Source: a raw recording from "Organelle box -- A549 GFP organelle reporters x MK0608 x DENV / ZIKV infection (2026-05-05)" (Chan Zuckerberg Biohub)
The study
Live A549 human lung adenocarcinoma cells, each well carrying one GFP organelle marker and one mCherry virus reporter, are imaged with no virus or with dengue or Zika virus, and with the antiviral MK-0608 (blocks viral genome replication) or its solvent DMSO.

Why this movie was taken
It is one of 16 fields of well F2, the uninfected, DMSO control; fields may overlap and are not independent replicates. Other wells with this marker hold uninfected cells with 30 µM MK-0608 (F3) and Zika-infected cells with DMSO (F4). Top left: GFP-TOMM20 (mitochondrial outer membrane), maximum projection that may not span the whole cell depth. Top right: label-free phase, one plane. Bottom left: mCherry pAL17, a Zika translocation sensor; from general knowledge, such sensors are anchored in the endoplasmic reticulum and enter the nucleus once cut by the viral protease. Bottom right: merge, GFP green, mCherry magenta. Spinning-disk confocal, 0.353 µm per pixel. Only 4 frames, at 0, 6, 12 and 18 h after the first; cells can move, divide or detach unseen between them. Fluorescence is reduced in size, shown at gamma 0.7 with fixed contrast; bright parts can saturate. Bleaching, drift and focus are uncorrected.

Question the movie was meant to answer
Without virus or antiviral, what do the cells, their mitochondria and the sensor signal look like over 18 h, and does anything change?

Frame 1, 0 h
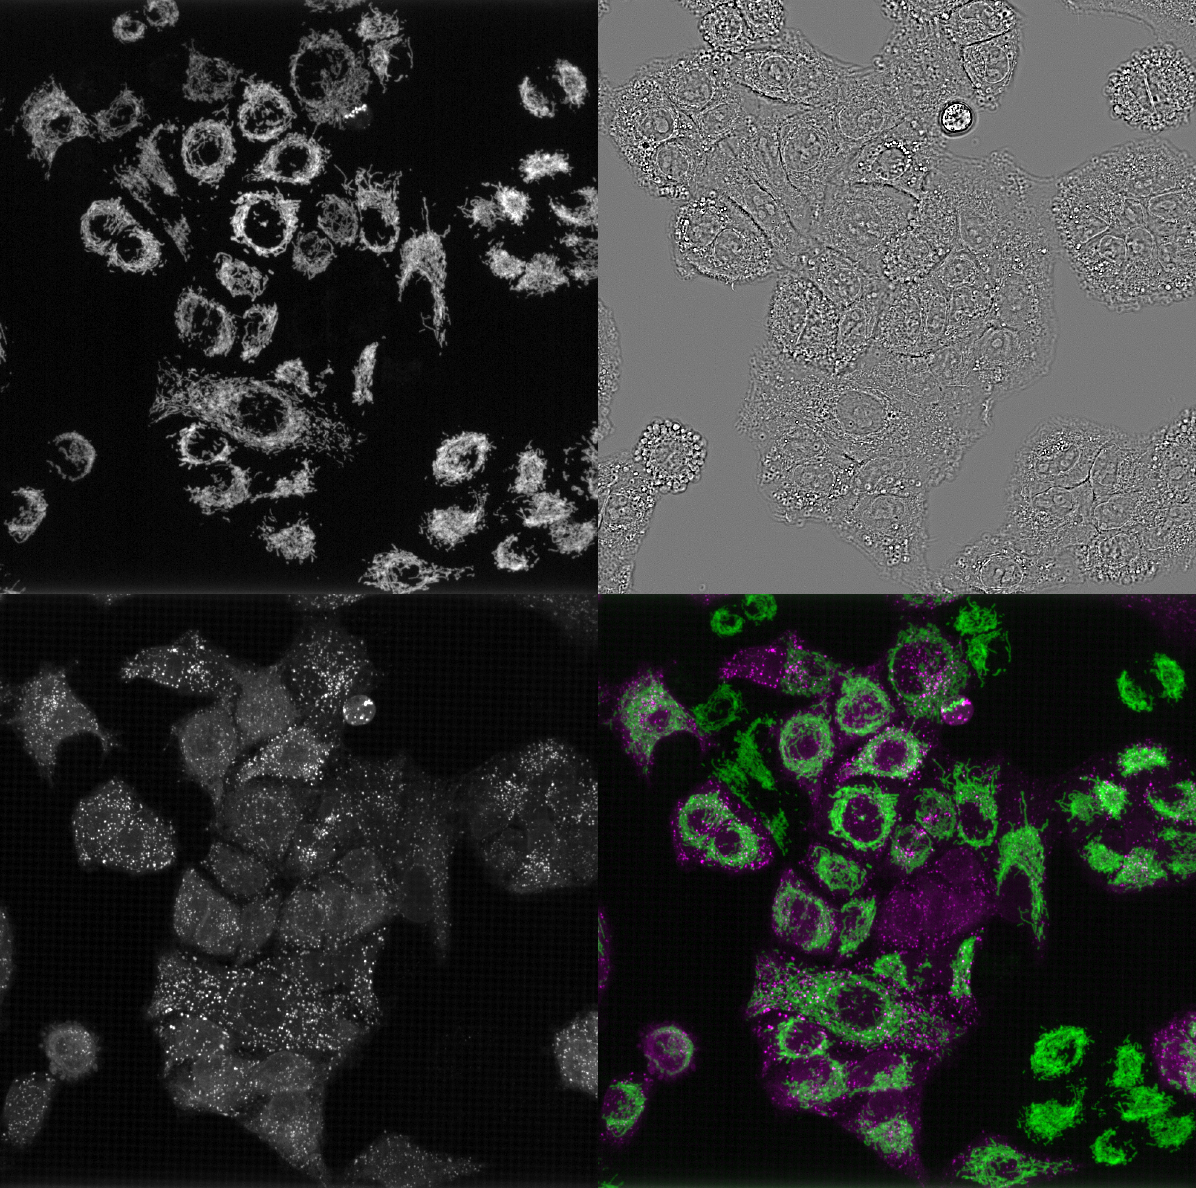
These A549 cells, a tumour line derived from alveolar epithelium, grow as cohesive islands with thin spread margins and bare substrate between them. TOMM20, part of the outer-membrane complex that imports proteins into mitochondria, outlines a network that fusion, fission and microtubule transport continually remodel. The sensor is a substrate for the Zika protease: held at the endoplasmic reticulum while intact, it should send mCherry into the nucleus once cut. With neither virus nor antiviral here, the field tests how far cells, mitochondria and sensor drift on their own.

At the start the cells look mostly healthy. Mitochondria form threads packed around dark nuclei, reaching toward the periphery in the large spread cells, with no widespread fragmentation. The sensor gives a cytoplasmic haze plus bright puncta, and no nucleus stands out clearly above its cytoplasm, as expected without protease. The puncta are perhaps mCherry accumulating in lysosomes, where it resists degradation, or aggregates; no marker here decides.

Expression is uneven: a central group carries sensor with little TOMM20, while a cluster at the lower right of the field shows TOMM20 with almost no sensor, so those cells could not report cleavage. One small, rounded, refractile cell, with compact bright TOMM20 and sensor signal, is probably dying, though mitosis is possible. Some neighbours are full of vesicles, possibly lipid or lamellar bodies.

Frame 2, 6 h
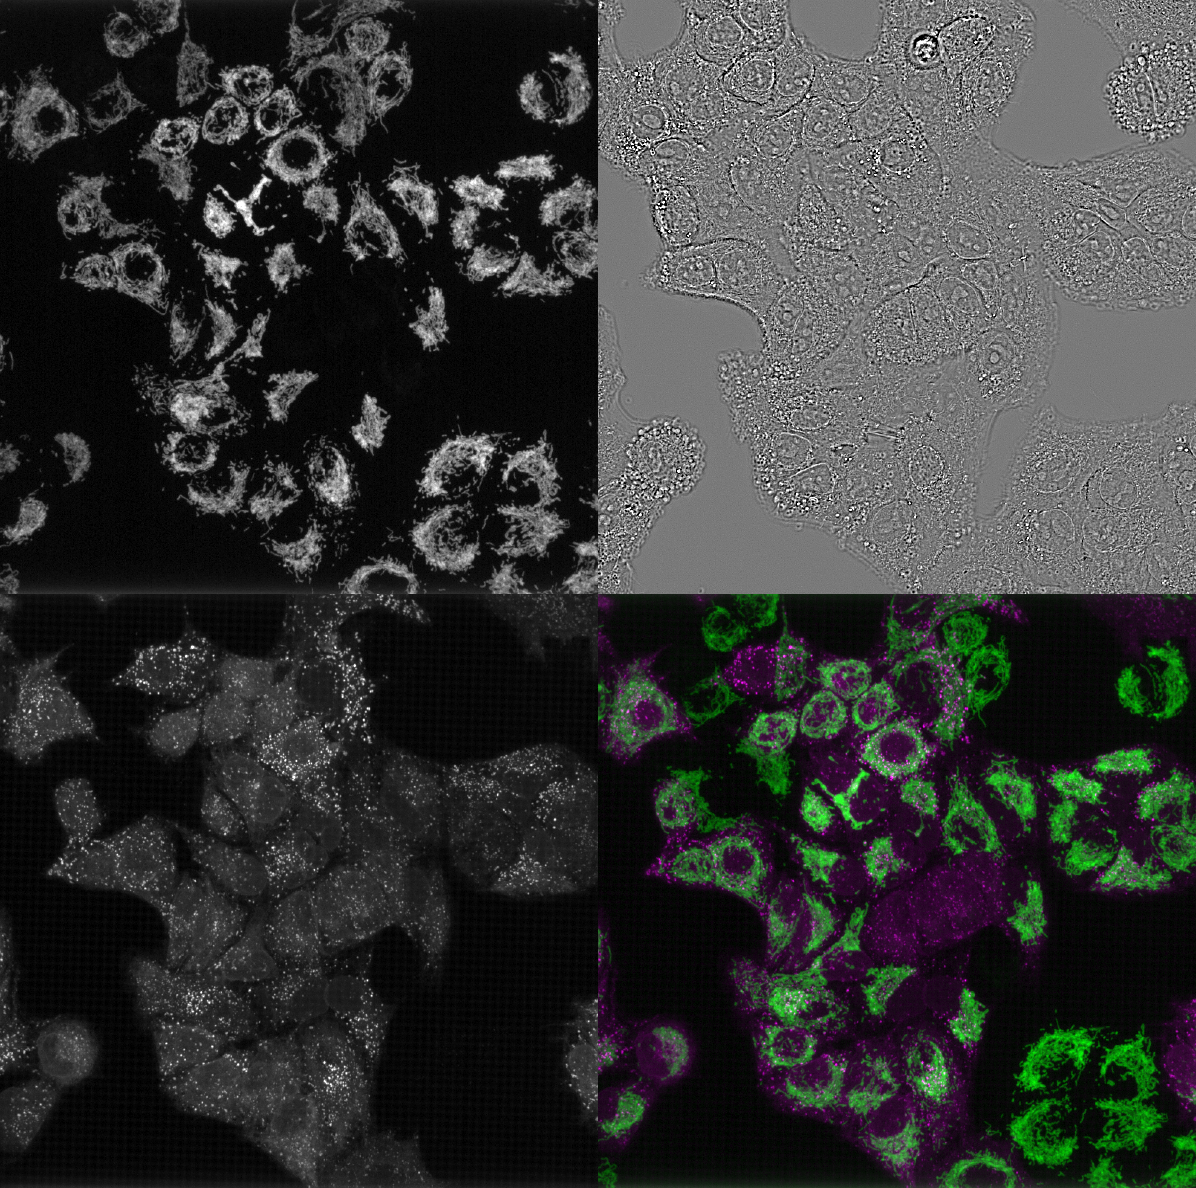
The cells are spreading and the islands merging, the normal behaviour of unperturbed epithelial-like cells with free substrate, driven probably by lamellipodial crawling and new cell-cell contacts. Cells now cover roughly 78% of the field, up from 70%, and the central sheet reaches the lower-right cluster across most of the former gap. In that cluster the cells have flattened, their TOMM20 networks opening into broad arcs of separate threads around or beside the nuclei. Phase shows fewer vesicle-packed cells near the top, perhaps from flattening rather than lipid loss, although some vesicle-rich cells persist.

Mitochondria remain mostly threadlike, with scattered short pieces at some margins but no general collapse. The exception is a very bright, dense Y-shaped mass in the central island. At 0 h one of the field's brightest TOMM20 networks ringed a large nucleus there, so the mass is probably that cell's mitochondria, bundled into thick arms. The sensor haze shows a nucleus beside the arms and phase shows flat rather than refractile cytoplasm, so the cell looks alive.

The refractile cell's bright signals are gone from their place. A smaller round body nearby lacks them and may be its remnant, which would favour death over mitosis. The sensor remains hazy and punctate without convincing nuclear accumulation, as expected without viral protease; in a few sensor-dim cells the nucleus is about level with the puncta-free cytoplasm.

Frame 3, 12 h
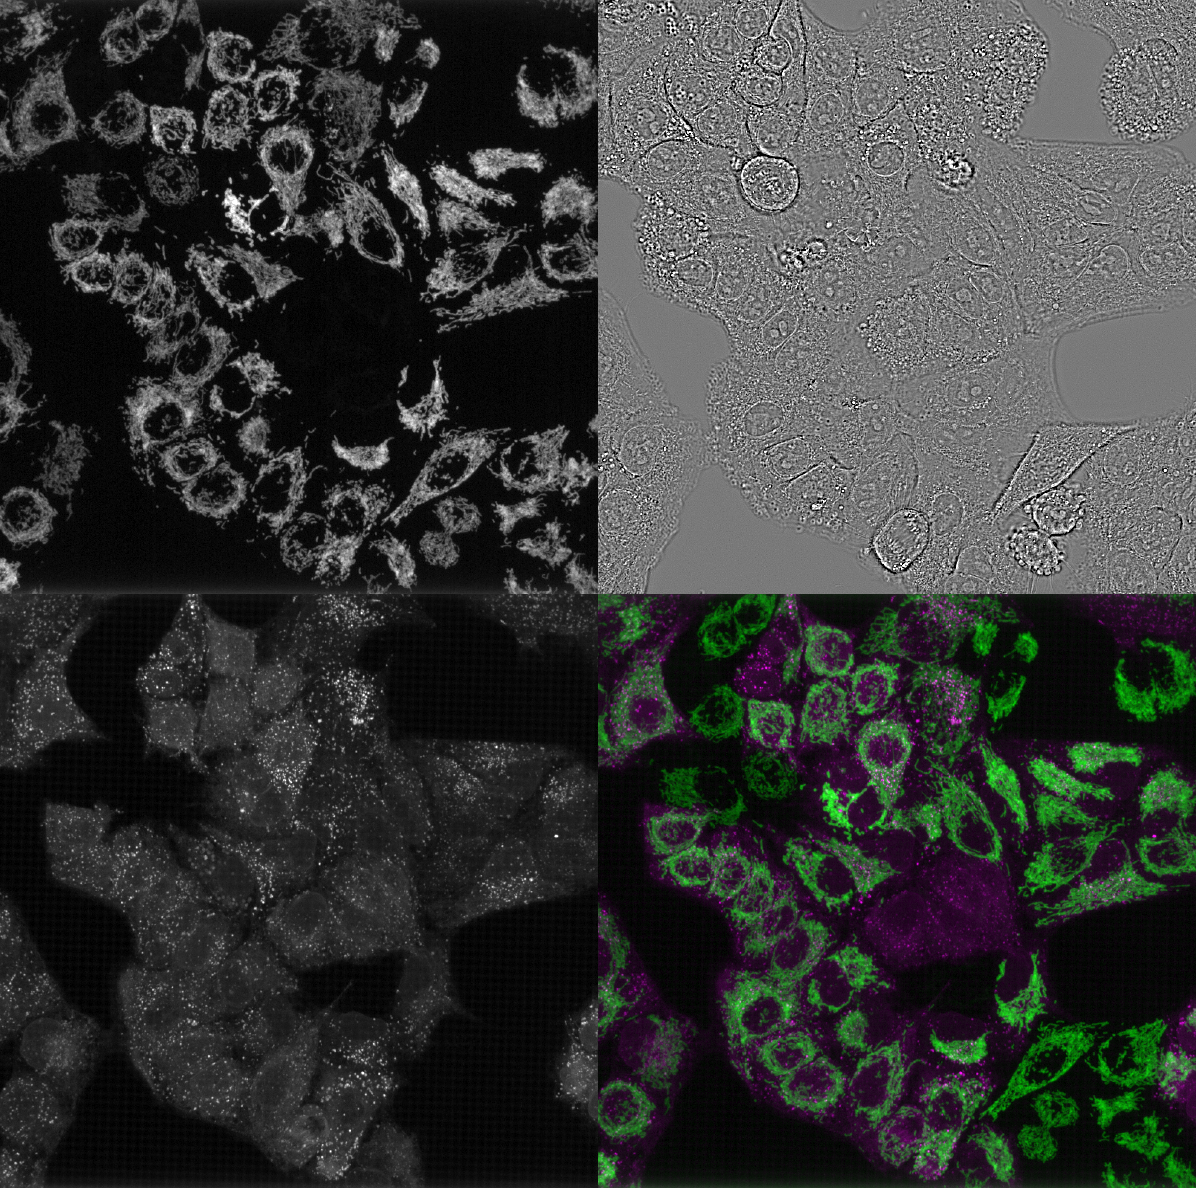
The cells are still closing bare gaps, now covering about 85% of the field, and several are dividing or have just done so, as expected of a healthy proliferating line. At the lower edge of the central sheet a cell has rounded up to over 20 µm; phase shows a striated, spindle-like band between granular ends, and its mitochondria are pushed out of a clear zone. It is probably in mitosis, though the chromosomes are unlabelled. In the lower-right cluster, two small, adjacent rounded cells with similarly dim TOMM20 are probably new daughters that have not yet respread. The large smooth-edged round cell in the upper sheet, with faint mitochondria scattered through it, is probably also in mitosis, when rounding and dispersal of the network are usual.

Near the right-hand gap, cells have stretched and their mitochondria now run as long threads along the cell axis, probably following microtubules. The vesicle-packed cell at the left edge has flattened, while a top margin has become more granular, so vesicle load varies without virus.

The bright mitochondrial mass persists as clumps plus an arc. The dark space inside the arc is a nucleus, outlined by the sensor haze, so these are mitochondria gathered around the nucleus of a persisting cell rather than loose remains. Two refractile, clumped bodies without matching TOMM20 may be dead-cell debris. The sensor still shows no clear nuclear accumulation.

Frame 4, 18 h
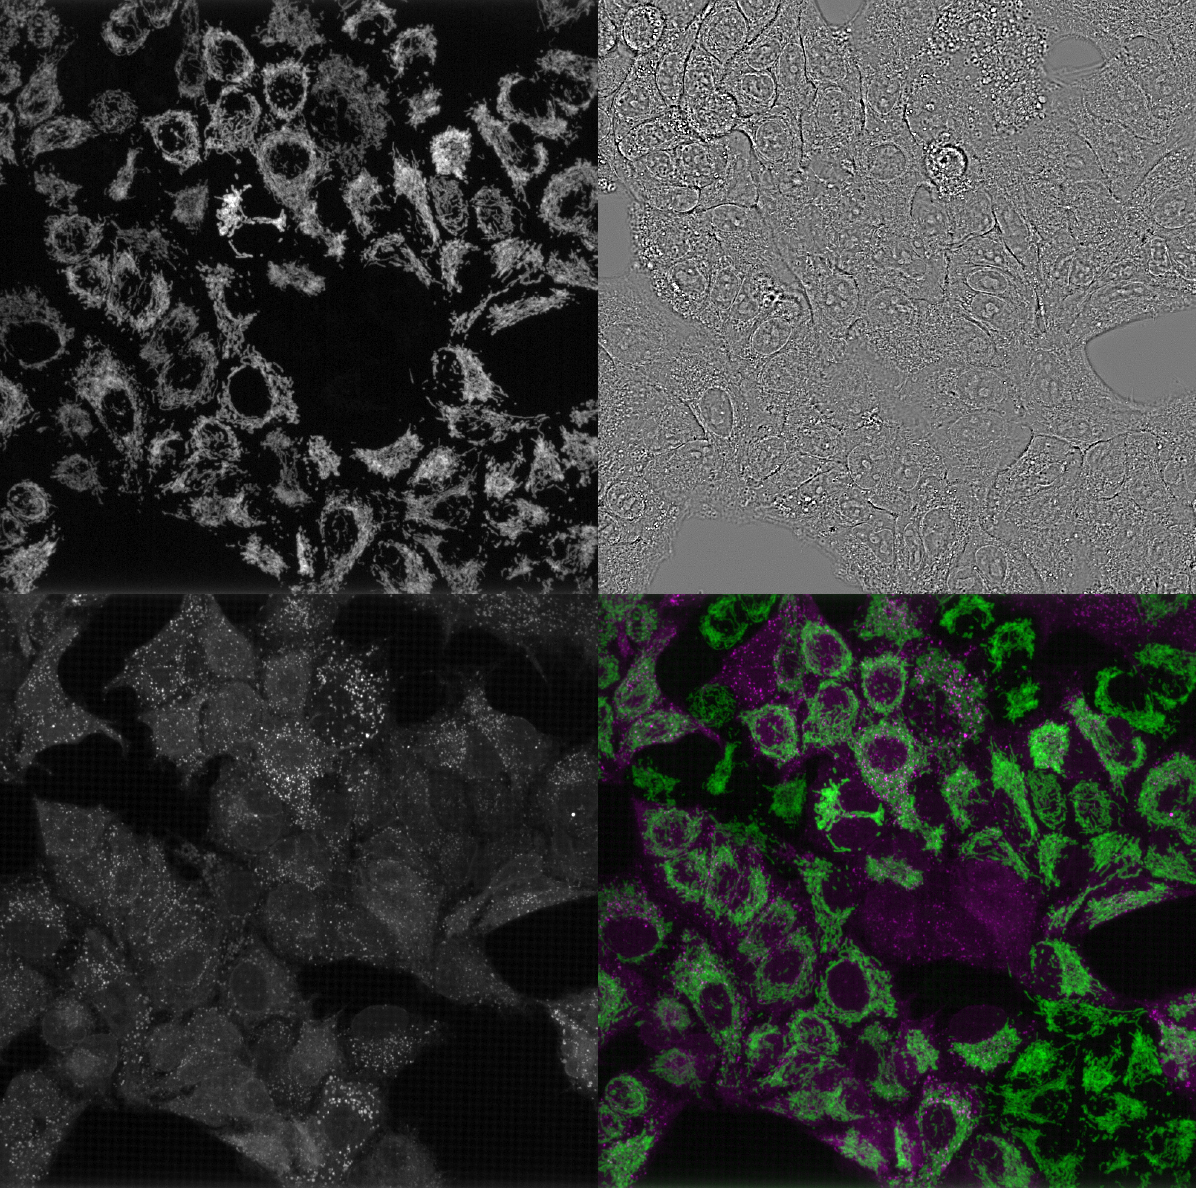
The cells have closed most of the remaining gaps and now form a nearly continuous sheet over about 93% of the field, so growth and spreading continued unhindered. Several rounded cells have given way to probable daughters: flat cells with open TOMM20 networks where the two small rounded cells sat in the lower-right cluster, and two adjacent, sensor-bright flat cells where the spindle-bearing cell stood at the lower edge. The dim-TOMM20 cell at the left edge, single at 12 h, is now replaced by two similarly dim cells. The large round cell has also left its place; two small, dim TOMM20 patches nearby might be its daughters. Another cell in the upper-left sheet has newly rounded, its faint mitochondria dispersed, and is probably entering mitosis.

Mitochondria remain threadlike without general fragmentation. The bright mass persists as thick, looped clumps with a branch that runs between two nuclei, so it probably belongs to a binucleate cell or two closely pressed ones. Its survival for 12 h in flat, intact cytoplasm argues for chronic mitochondrial clumping, perhaps from excess TOMM20, rather than rapid death. One round refractile body, probably a dead cell, and a small debris clump remain on the sheet.

The sensor stays hazy and punctate. A few nuclei roughly match or slightly exceed their dim cytoplasm, as at earlier times; nuclei in Zika wells of this experiment become several times brighter. The puncta have dimmed by about a quarter since 0 h, but they do so in infected and drug-treated wells too, so bleaching or culture age is likelier than a change particular to this field. The central cells still show almost no TOMM20, so the uneven expression is stable.

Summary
A549 cells crawl, adhere and divide until they cover free substrate, while mitochondria continually remodel within them. At 0 h the cells formed separate islands, covering about 70% of the field, with threadlike TOMM20 networks around the nuclei. By 6 h the central island had reached the lower-right cluster, whose cells flattened and opened their networks. At 12 h cells near the right-hand gap had stretched, with mitochondria along their long axis, probably following microtubules. Several cells were rounded then, one with a spindle-like band, and by 18 h flat, often paired cells stood in or near their places, consistent with mitosis and respreading. A nearly continuous sheet then covered about 93% of the field.

The sensor should stay at the endoplasmic reticulum until viral protease cuts it; a similar flavivirus reporter stayed out of the nucleus in mock-infected cells (PMC9640912). Here it stayed hazy and punctate throughout, without strong nuclear accumulation. Occasional refractile bodies were probably dying cells or debris; they were too few to suggest spreading damage.

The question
Uninfected, solvent-treated cells stayed largely healthy but did not stay constant: they spread and evidently multiplied from 0 to 18 h. Their mitochondria changed layout with cell shape yet remained mostly threadlike in all four frames. The sensor showed no convincing translocation; in a few dim cells, from the start, nuclei matched or slightly exceeded their cytoplasm, whereas nuclei in Zika wells became several times brighter. The puncta dimmed by about a quarter, as they did in drug-treated and infected wells, so this is not particular to this field; bleaching or culture age could explain it.

The movie answers clearly for general appearance, and only partly for stability. Six-hour gaps hide the course of divisions and deaths, no nuclear marker supports full measurement, and without an untreated well a solvent effect cannot be judged.

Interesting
1. A bright, clumped, branched TOMM20 mass persists in the central island from 6 to 18 h, where one of the brightest networks ringed a large nucleus at 0 h. By 18 h its branch runs between two nuclei. It could be mitochondrial clumping from excess TOMM20, perhaps in a cell that failed to complete division. I am fairly sure it is one persisting object, unsure of its cause. Frequent imaging with DNA, membrane-potential and plasma-membrane dyes would help.

2. A central patch keeps sensor with almost no TOMM20, while lower-right cells show the reverse. Patches persisting for 18 h suggest inherited differences in transgene presence or silencing. The pattern is clear, its cause a guess. Sorting, copy-number PCR and clonal tracking would test it.

3. An unusually large cell near the top, apparently the same throughout, has a dim, widespread mitochondrial network and bright sensor puncta; vesicle-rich cytoplasm lies nearby. It could be polyploid or senescent-like, with sensor accumulating in lysosomes, where mCherry keeps fluorescing (PMC3931630). Identity is fairly likely, the state speculative. DNA content, senescence-associated β-galactosidase, LAMP1 and lipid stains would distinguish these.

